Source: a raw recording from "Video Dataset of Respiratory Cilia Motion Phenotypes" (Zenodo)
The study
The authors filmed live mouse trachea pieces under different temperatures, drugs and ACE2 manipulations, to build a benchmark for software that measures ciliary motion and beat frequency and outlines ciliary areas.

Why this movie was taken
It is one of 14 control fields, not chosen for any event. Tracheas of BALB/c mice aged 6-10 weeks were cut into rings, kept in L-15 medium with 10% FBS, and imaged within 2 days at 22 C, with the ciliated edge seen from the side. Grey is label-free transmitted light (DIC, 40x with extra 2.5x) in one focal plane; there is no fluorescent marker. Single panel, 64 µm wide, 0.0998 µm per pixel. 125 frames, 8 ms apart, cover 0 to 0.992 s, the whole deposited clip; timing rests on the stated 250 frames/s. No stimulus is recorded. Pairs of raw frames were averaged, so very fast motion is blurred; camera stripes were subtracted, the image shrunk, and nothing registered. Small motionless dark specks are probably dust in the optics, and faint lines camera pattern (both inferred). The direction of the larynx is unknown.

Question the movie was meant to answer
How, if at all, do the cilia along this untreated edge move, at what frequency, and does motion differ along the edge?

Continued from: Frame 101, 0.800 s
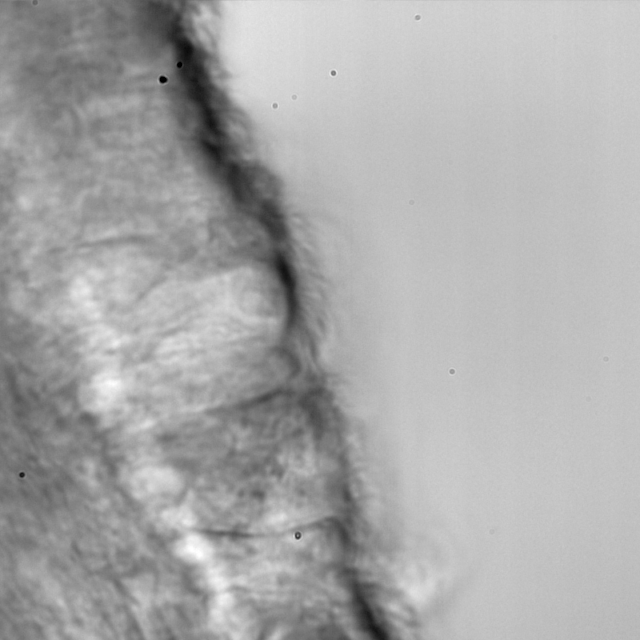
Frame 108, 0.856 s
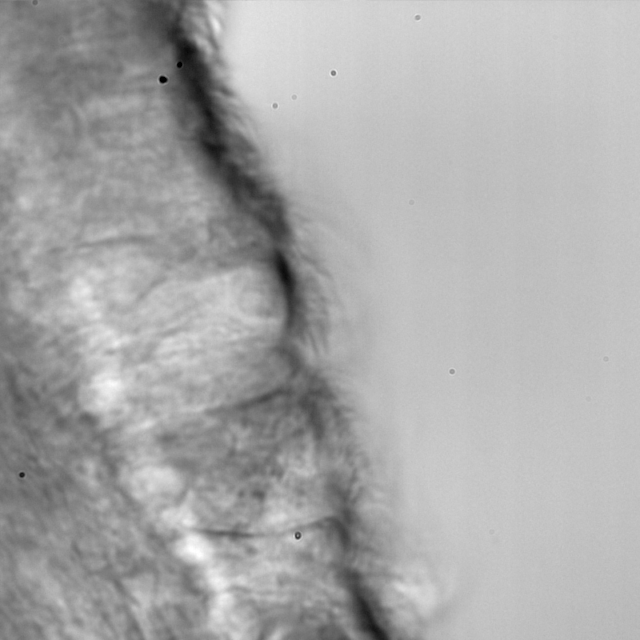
The middle cell slowly comes upright. Its strands still incline toward the next cell at 0.816 to 0.832 s, then open outward by 0.848 to 0.856 s, about 0.2 s after the lean began. Leaning over near 0.65 s took only a few hundredths of a second, so this cell goes over faster than it comes back, as expected if the sweep toward the next cell is the effective stroke. Visible flow would be needed to confirm it.

The next cell's far cilia lift from the surface by 0.832 to 0.856 s, so its whole apical surface now carries separate, outward strands.

Among the upper cells, the blunt mound nearest the middle cell slides a little toward that cell and flattens by 0.816 s, short strands bristle at about 0.832 s, and the far cilia look smoother by 0.848 to 0.856 s. Fine, curved border cilia reach into the lumen as this happens. The groups remain at different stages because their periods differ.

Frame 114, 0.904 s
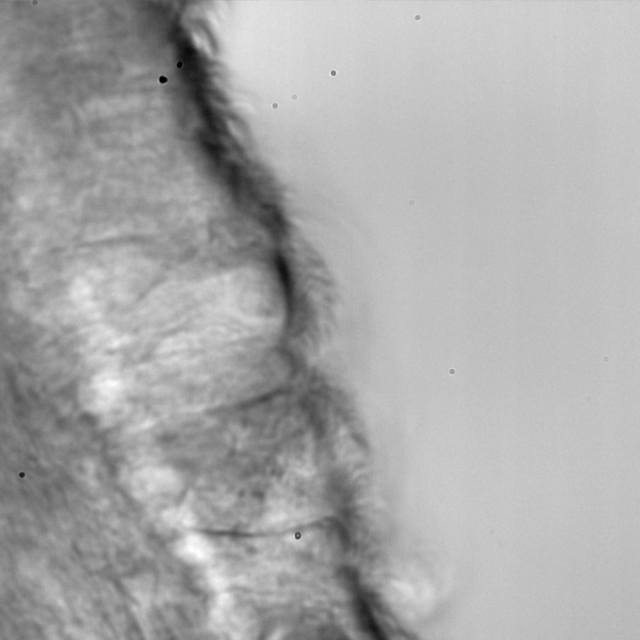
The next cell rebuilds its dome. Cilia nearest the middle cell curve together by 0.880 to 0.904 s while the far ones spread as a fan, the same arrangement as near 0.43 s, again 0.47 to 0.48 s earlier. This cell is now well into its third dome phase with an almost unchanged period near 2 Hz.

The middle cell's cilia stand outward from 0.856 s as crowded, hooked strands with tips bent toward the next cell, and they hold this spread at 0.904 s. No lean intervenes, as expected for the upright part of a 3 Hz beat; counting every crowded posture as a stroke would overstate its rate.

The upper cells' far cilia draw out along the surface at 0.872 to 0.888 s and curve away by 0.904 s. Those nearer the middle cell are still smooth at 0.880 s and bristle from 0.888 s. A short lag of this kind could be metachronal, but lags among the upper cells do not keep one direction. Net flow is still not visible.

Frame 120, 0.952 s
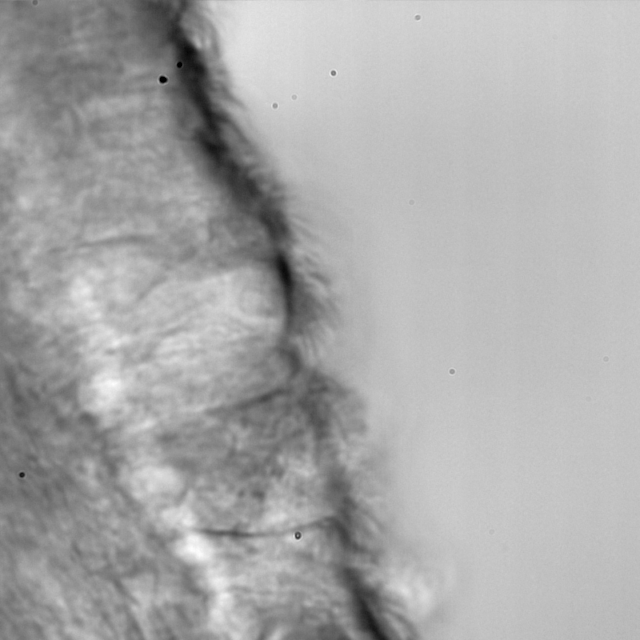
The next cell's dome peaks and begins to tip. It is fullest at 0.912 to 0.936 s, repeating the postures near 0 and 0.464 s, and by 0.952 s its edge is blunt and the far cilia draw into longer strands as a new fold starts. Three domes at intervals of about 0.47 s make this the most regular beat on the edge.

The middle cell's outward cilia draw into a point at 0.920 to 0.944 s as those nearer the upper cells start to lean before the rest, and by 0.952 s the whole tuft inclines toward the next cell. The cilia of one cell thus begin a stroke slightly out of step, probably because their axonemes are coupled but not locked.

The upper cells' far cilia are looped outward at 0.904 to 0.928 s and lie lower by 0.944 to 0.952 s. Nearer the middle cell, a tuft stands out at 0.928 to 0.944 s. Fine border cilia reach outward at 0.952 s.

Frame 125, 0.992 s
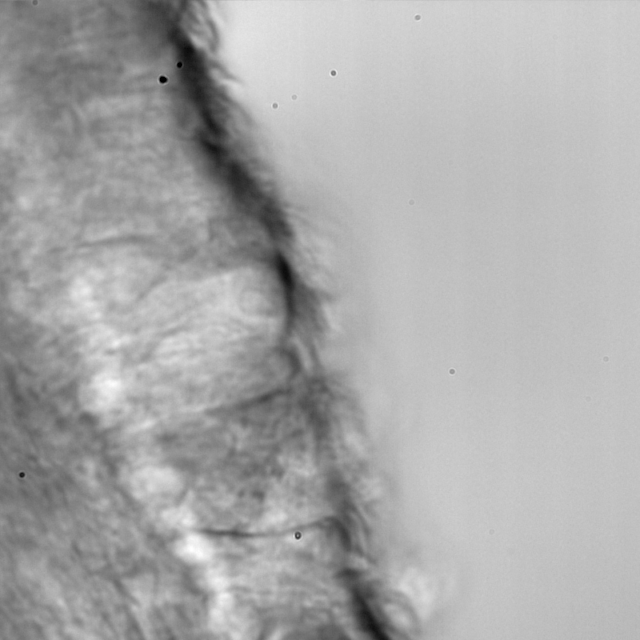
The middle cell leans over once more as the clip ends. Its cilia tip from 0.952 s and gather toward the next cell by 0.976 to 0.992 s. Counting this, dense leans fall near 0.02, 0.32, 0.68 and 0.99 s, three intervals averaging about a third of a second, so this cell beats at 3 Hz.

The next cell's far cilia lie down again as parallel strands by 0.968 to 0.992 s while the tuft near the middle cell collapses, starting its third fold. The upper cells' far strands settle along the surface at 0.968 to 0.976 s and begin to stand out by 0.992 s.

Overall, this untreated edge beats throughout, but slowly and unevenly: about 2 Hz in the next cell, 3 Hz in the middle cell, and 4 to 5 Hz in the upper cells and the cell beyond the next one. Mouse tracheal cilia in similar medium at 22 to 24 C averaged 12.6 Hz (PMC4199259). Neighbours are not locked to a common rate, and effective-stroke direction and net transport remain unproven.

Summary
Multiciliated cells line this tracheal edge. From other work, dynein-driven sliding bends each axoneme, and coordinated strokes move mucus. Here the cilia beat for the whole 0.992 s while cell borders stay fixed, so the motion is ciliary rather than tissue drift.

The middle cell's cilia stand outward (near 0.19, 0.54 and 0.88 s), tip toward the next cell and form a dense lean near 0.02, 0.32, 0.68 and 0.99 s, lingering there before slowly opening. The next cell's cilia form a dome near 0, 0.46 and 0.93 s, fold flat by 0.14 and 0.61 s, stay low for nearly 0.2 s, then rise. The fold starts at the end farthest from the middle cell and takes some 80 to 100 ms to cross the cell; the rise runs the other way. The upper cells farthest from the middle cell lie flat about every 0.2 s (0.15, 0.35, 0.58 s), less regularly later. The cell beyond the next one sweeps long cilia about every 0.2 s, with crests running toward the next cell.

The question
The movie answers most of it. The cilia beat, and the rate differs between neighbours. Posture repeats after 0.47 s in the next cell (2.1 Hz, two full cycles), 0.34 s in the middle cell (3 Hz, three cycles), about 0.2 s in the far upper cells and in the cell beyond the next (5 Hz), and 0.26 s in the upper cells closest to the middle cell (3.8 Hz). Only that last stretch also shows an 11 Hz component, so its rate is less certain.

Motion therefore differs along the edge in frequency, phase and posture. With unequal periods, the order between neighbouring cells drifts. Phase lags inside the next cell and the cell beyond it are repeatable; a wave through the upper cells, or along the whole edge, is not established. The middle cell goes over faster than it returns, which suggests an effective stroke toward the next cell, but no tracer shows flow. Single-plane imaging and 8 ms averaging limit stroke shape, and one second holds only two or three beats of the slow cells.

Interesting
1. This edge is slow. Mouse trachea in L-15 with 10% serum averaged 12.6 Hz at 22 to 24 C (PMC4199259), and another control field of this dataset contains patches at 9 to 14 Hz. Confidence in the slowness is high; its cause is unknown. Tissue ageing or local damage are possible. Isolated mouse tracheal cilia fall to about 3 Hz at pH 7.0 (PMC11312401), and trachea lacking neuronal nitric oxide synthase beats near 2 Hz (PMC8008965). Filming one field over time while restoring pH or adding a nitric oxide donor would test these.

2. Adjacent cells beat at 2 and 3 Hz without locking. Fluid coupling may be too weak at these rates, or the cells may differ in ATP, calcium or cAMP. Confidence is high for the difference, low for the cause. Raising medium viscosity, or imaging calcium with beating, could separate these.

3. The next cell keeps its cilia low, as a layer about 10 µm long, for nearly 0.2 s per beat. This could be a rest between beats, as intervals lengthen in slowed isolated cilia (PMC11312401), or a slow recovery near the surface. Confidence is moderate. Sparse axoneme labelling at higher speed would tell.

